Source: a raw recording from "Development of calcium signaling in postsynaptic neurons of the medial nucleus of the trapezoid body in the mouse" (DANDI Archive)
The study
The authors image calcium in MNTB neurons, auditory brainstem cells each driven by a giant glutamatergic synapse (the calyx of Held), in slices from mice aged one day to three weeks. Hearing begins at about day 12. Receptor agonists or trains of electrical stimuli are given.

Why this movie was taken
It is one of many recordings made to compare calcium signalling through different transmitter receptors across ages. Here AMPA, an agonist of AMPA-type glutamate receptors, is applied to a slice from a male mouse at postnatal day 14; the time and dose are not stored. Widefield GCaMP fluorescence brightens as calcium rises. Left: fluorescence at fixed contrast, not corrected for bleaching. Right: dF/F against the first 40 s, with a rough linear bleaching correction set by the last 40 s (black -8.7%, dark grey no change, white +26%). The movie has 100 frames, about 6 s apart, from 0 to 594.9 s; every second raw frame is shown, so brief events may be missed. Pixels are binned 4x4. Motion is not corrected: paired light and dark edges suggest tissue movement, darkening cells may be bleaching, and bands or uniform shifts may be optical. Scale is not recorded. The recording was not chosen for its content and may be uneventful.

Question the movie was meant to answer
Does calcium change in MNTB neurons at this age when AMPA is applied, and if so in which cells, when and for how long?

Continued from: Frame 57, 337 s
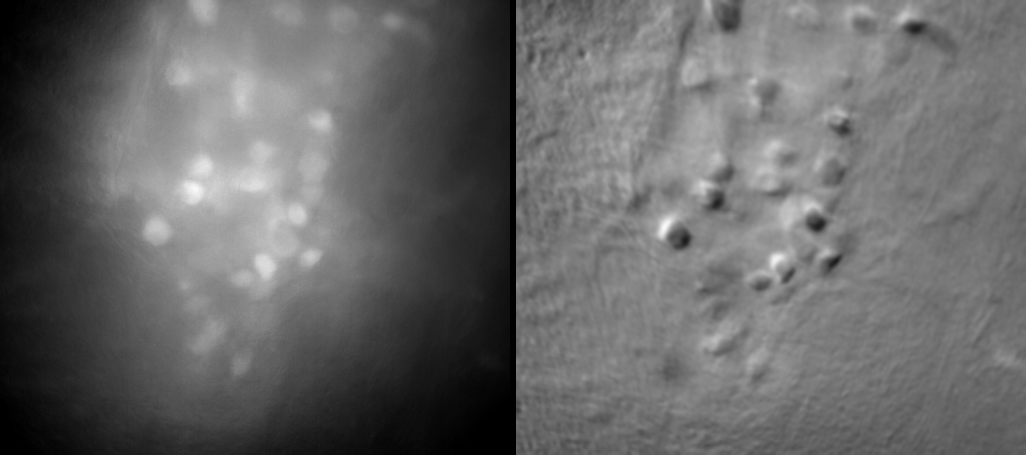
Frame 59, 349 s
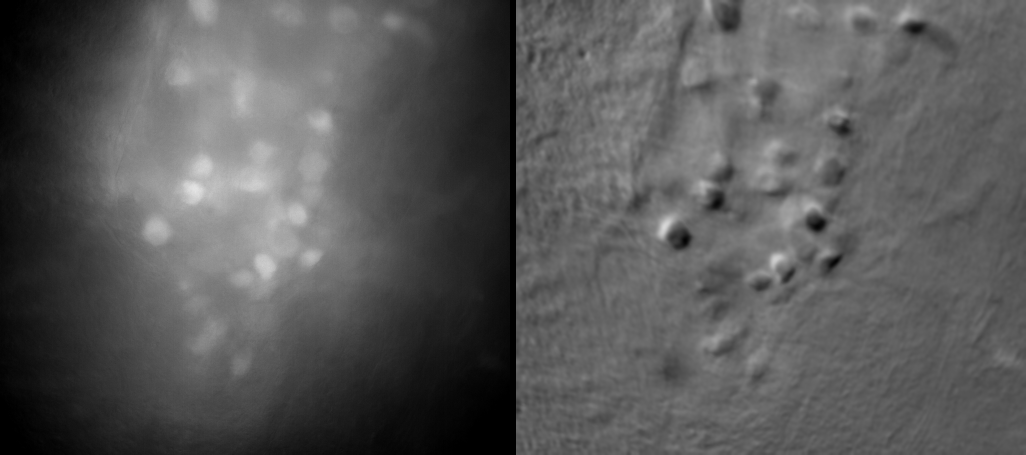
The glow over the nucleus is now falling quickly, but the fall does not look like cells clearing calcium. Between 337 and 349 s somata, neuropil and the cell-poor tissue on both sides dim together, from about 8 to 5% above the starting level, with no side leading as one did when the response arrived. Bright neurons that never responded lose contrast too, which retreating calcium in the unfocused tissue beneath them should not cause. An illumination or focus change is therefore the likeliest main cause, with bleaching that the linear correction misses; some genuine decline as AMPA washes out could be hidden inside it.

The lower-row neuron keeps its bright patch and dark crescent, and its soft-edged neighbour stays a little lighter than the tissue around it, though less so than before. The large edge neuron and the nearby pair keep their rims, so the slice is still displaced. How long the tissue stayed calcium-loaded beyond about 330 s cannot be read from this fall.

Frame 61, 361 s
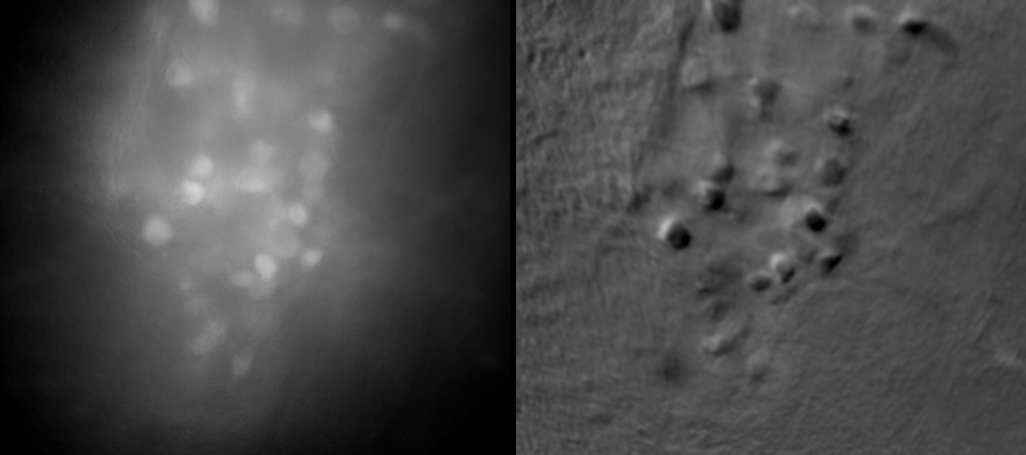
The principal neurons show no new calcium rise from 349 to 361 s, and the shared dimming goes on, from about 5 to 2% above the starting level, in somata, neuropil and the cell-poor tissue alike. Because distant parts of the field continue down together, and unresponsive bright cells with them, falling illumination or a focus change still explains the loss better than calcium extrusion alone. The tissue-wide response has therefore not been shown to end here; it has been lost to view.

The soft-edged source in the lower cluster stays slightly lighter than the tissue around it, but its excess is shrinking, and the lower-row neuron keeps its light patch and dark crescent. Neither is visibly shedding a calcium load separately from the shared change.

The slice has eased back a little further, although the large edge neuron and the nearby pair keep their rims because most of the displacement remains. Nearly three minutes after the first soma rose at 192 s, the earliest responders are no brighter than their surroundings, while any remaining calcium in deeper tissue cannot be separated from the dimming.

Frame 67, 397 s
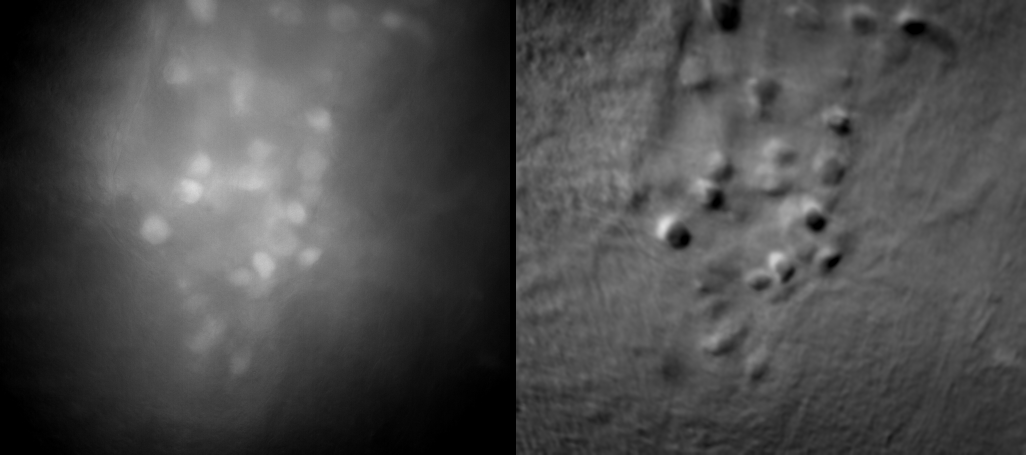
The slice is moving again, and the principal neurons show no calcium rise that can be separated from that movement. They change little from 361 to 379 s. From about 385 s, and most clearly by 397 s, the somata shift slightly further toward their light sides. The large edge neuron, the pair beside it and the two tip somata all gain stronger light and dark relief, as does the texture of the cell-poor tissue.

The lower-row neuron's light patch strengthens in step with the edge neuron's rim while its dark crescent persists. Allowing for the shift, it gains nothing over its surroundings, so this strengthening is displacement and not a second response; it does not bear on the earlier rise. Light areas within the lower cluster also brighten modestly by 397 s, but the surrounding nucleus lightens too, so a renewed response is not established.

The shared direction suggests mechanical drift, perhaps from perfusion, though slow tissue swelling is possible. Neither reveals whether AMPA is still present.

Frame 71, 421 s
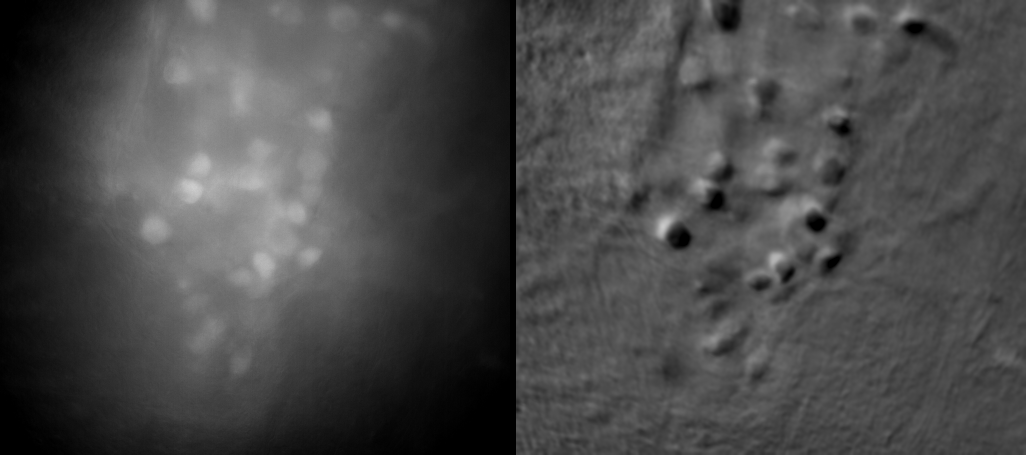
The principal neurons show no new calcium rise and no cell-specific recovery from 397 to 421 s. The movement seen at 397 s has not continued: the large edge neuron, the pair beside it and the tip somata keep nearly the same light and dark relief, so the slice is again roughly holding its displaced position.

The lower-row candidate and the light areas within the lower cluster fade slightly by 415 to 421 s, but neighbouring neuropil and cell-poor tissue darken with them. Falling illumination or bleaching beyond the linear correction is therefore likelier than calcium extrusion. The modest lightening of the lower cluster at 397 s did not develop into a response, which favours movement or background change as its cause.

If AMPA is still present, it is not driving a growing or oscillating calcium signal visible at this sampling. A small steady elevation, with entry balanced by clearance, could remain hidden beneath the displacement.

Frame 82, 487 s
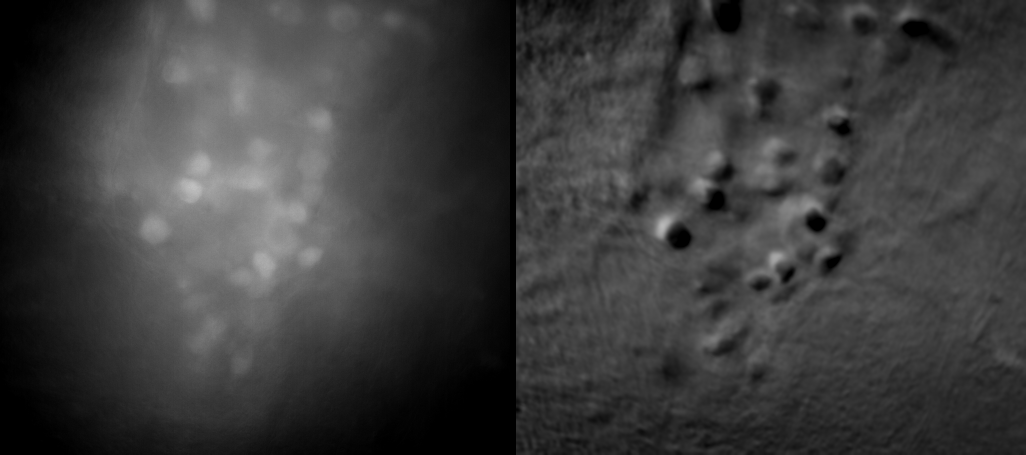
The principal neurons hold a steady state from 421 to 475 s, with no new calcium rise, oscillation or selective recovery. The large edge neuron, the pair beside it and the lower-row candidate keep the same light and dark relief, so the slice has stayed in its displaced position and any residual AMPA-driven calcium remains hidden beneath it.

Between 475 and 487 s, somata, neuropil and cell-poor tissue all darken together, most strongly toward the top and bottom of the field. This is too abrupt for bleaching and too widespread for calcium extrusion by neurons, so an illumination change is likeliest, much like the banded dimming at 24 s. The tip soma farthest from the cluster loses most of its light appearance, but the tissue around it darkens as well, so this is not clear recovery. The soft-edged cell keeps its slight excess, which still cannot distinguish lasting calcium entry from displacement or defocus.

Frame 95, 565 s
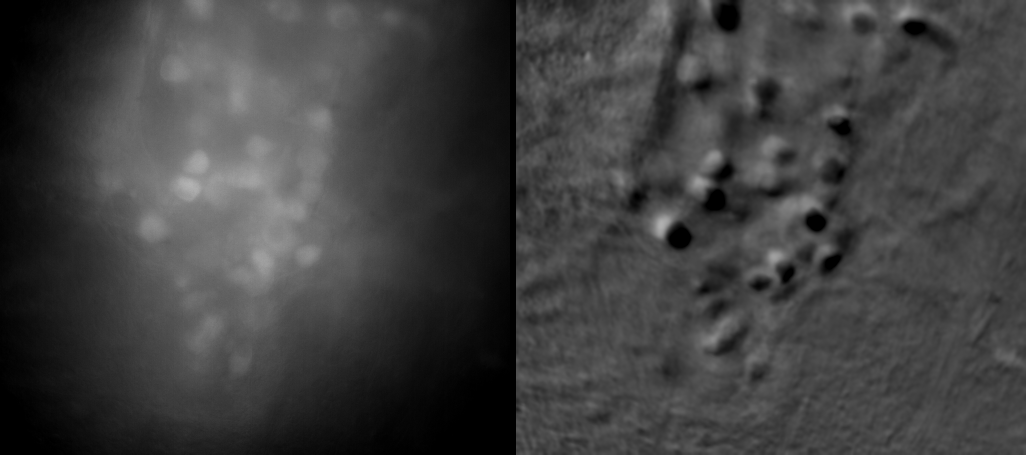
The principal neurons show no new calcium rise or selective recovery between 487 and 565 s; only the slice's position and the shared background change. By 499 s the top and bottom of the field lighten again while the middle of the nucleus hardly changes. The field then darkens by 529 s and lightens by 541 s, in cells and cell-poor tissue alike. Such reversible swings, partly in bands that ignore anatomy, confirm that much of the dimming at 487 s was optical, not calcium extrusion.

From about 529 s the somata shift slightly further toward their light sides. The tip somata gain stronger relief, and the one farthest from the cluster looks light again, so its fading at 487 s was not recovery from a response. The large edge neuron's dark side also deepens slightly, as continued drift would produce.

The lower-row neuron and its soft-edged neighbour barely change in appearance, so any lasting calcium entry still cannot be separated from displacement. Because the bleaching correction is set by the final 40 s, near-baseline dF/F here cannot show that AMPA-driven calcium has cleared.

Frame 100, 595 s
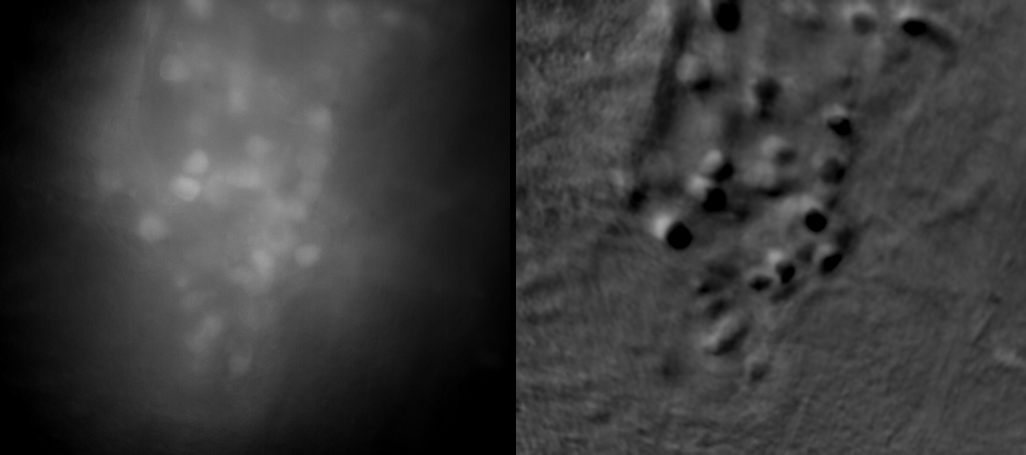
The principal neurons end the recording without a new calcium rise or selective recovery: from 565 to 595 s each soma keeps its light and dark relief, so the slice is holding its displaced position. The field dims at 571 to 577 s toward its top and bottom and recovers there by 583 s while the middle of the nucleus hardly changes, another optical swing rather than calcium moving.

Over the whole movie, the one response is the rise that began at about 186 to 192 s. A few dim somata brightened first, then a glow swept across the nucleus within about 15 s, stayed high to about 330 s and was lost in a shared dimming. Its timing and spread fit AMPA acting on neurons and neuropil, although the application time is unknown. The brightest, sharply focused somata never clearly joined. Low receptor calcium permeability is a weak explanation, because AMPA receptors at this synapse carry little GluA2 and stay calcium-permeable through development [PMC6961283]. Bleached or calcium-loaded cells near the cut surface, which in young cortical slices do not respond to stimulation [PMC11232372], potassium currents and fast clearance remain possible.

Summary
MNTB principal neurons receive glutamate from a calyx of Held. AMPA receptors can raise their calcium directly or by depolarizing them and opening calcium channels; pumps, exchangers and stores shape the fall. From 0 to about 180 s the slice drifted and most neurons were quiet, though one lower-row soma brightened slowly from about 126 s. At 192 s a dim round soma in the lower cluster rose across its whole body, followed by 198 to 204 s by a soft-edged neighbour and two somata in the row farthest from the tip. Meanwhile a broad rise swept across the field, reaching half its height at about 195 s on the side facing the first responder and about 209 s on the other. It peaked near 228 s, about 17 to 19% up in raw fluorescence over much of the nucleus. The round soma and the first far-row soma lost half or more of their excess by 228 s and all of it by about 300 s; the tissue stayed raised to about 330 s. A near-simultaneous dimming of somata and cell-poor tissue at 337 to 367 s, with a partial slip of the slice, looks at least partly optical. Later frames show drift, bands and field-wide swings, but no new response.

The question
Yes, probably. Calcium rises from about 186 to 192 s in a few resolved somata and, more strongly, in the unfocused cells and neuropil of the nucleus. The resolved somata carry an excess for roughly 40 to 100 s; the tissue stays elevated for at least two minutes, with its end hidden. A lamp change does not explain the rise: it travelled, was largest over the nucleus and did not raise the contrast of the bright somata in proportion. Another P14 slice given AMPA in this dataset shows a similar sustained rise. Most bright, focused somata, including the large edge neuron, show no clear response of their own. The application time is not stored, so the link to AMPA rests on this pattern. The correction set by the final 40 s prevents reliable late amplitudes.

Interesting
First, dim somata responded while the brightest ones did not. AMPA receptors here carry little GluA2 and remain calcium-permeable [PMC6961283], so permeability alone is a poor explanation. The bright cells might be calcium-loaded and damaged near the cut surface; such GCaMP-filled cells in young cortical slices do not respond to stimulation [PMC11232372]. Confidence is low to moderate. A cell-death dye, two-photon imaging at several depths and a high-potassium stimulus at the end would test it.

Second, the rise crossed the field in about 14 s, but the later fall was simultaneous to within about a second. The first suits agonist spreading through tissue; the second suits an optical or mechanical change. Confidence is moderate. Logged perfusion times, a calcium-insensitive reference dye and an AMPA-receptor antagonist would separate them, and cell-type-specific GCaMP would show whether neuropil or glia contribute.

Third, one lower-row neuron began to rise about a minute before the others. It might sense low AMPA, have drifted in focus or be depolarizing on its own. A compact patch in the cell-poor tissue also brightened by 186 to 192 s and stayed faintly light. Confidence is low. Faster sampling and repeated doses would help.

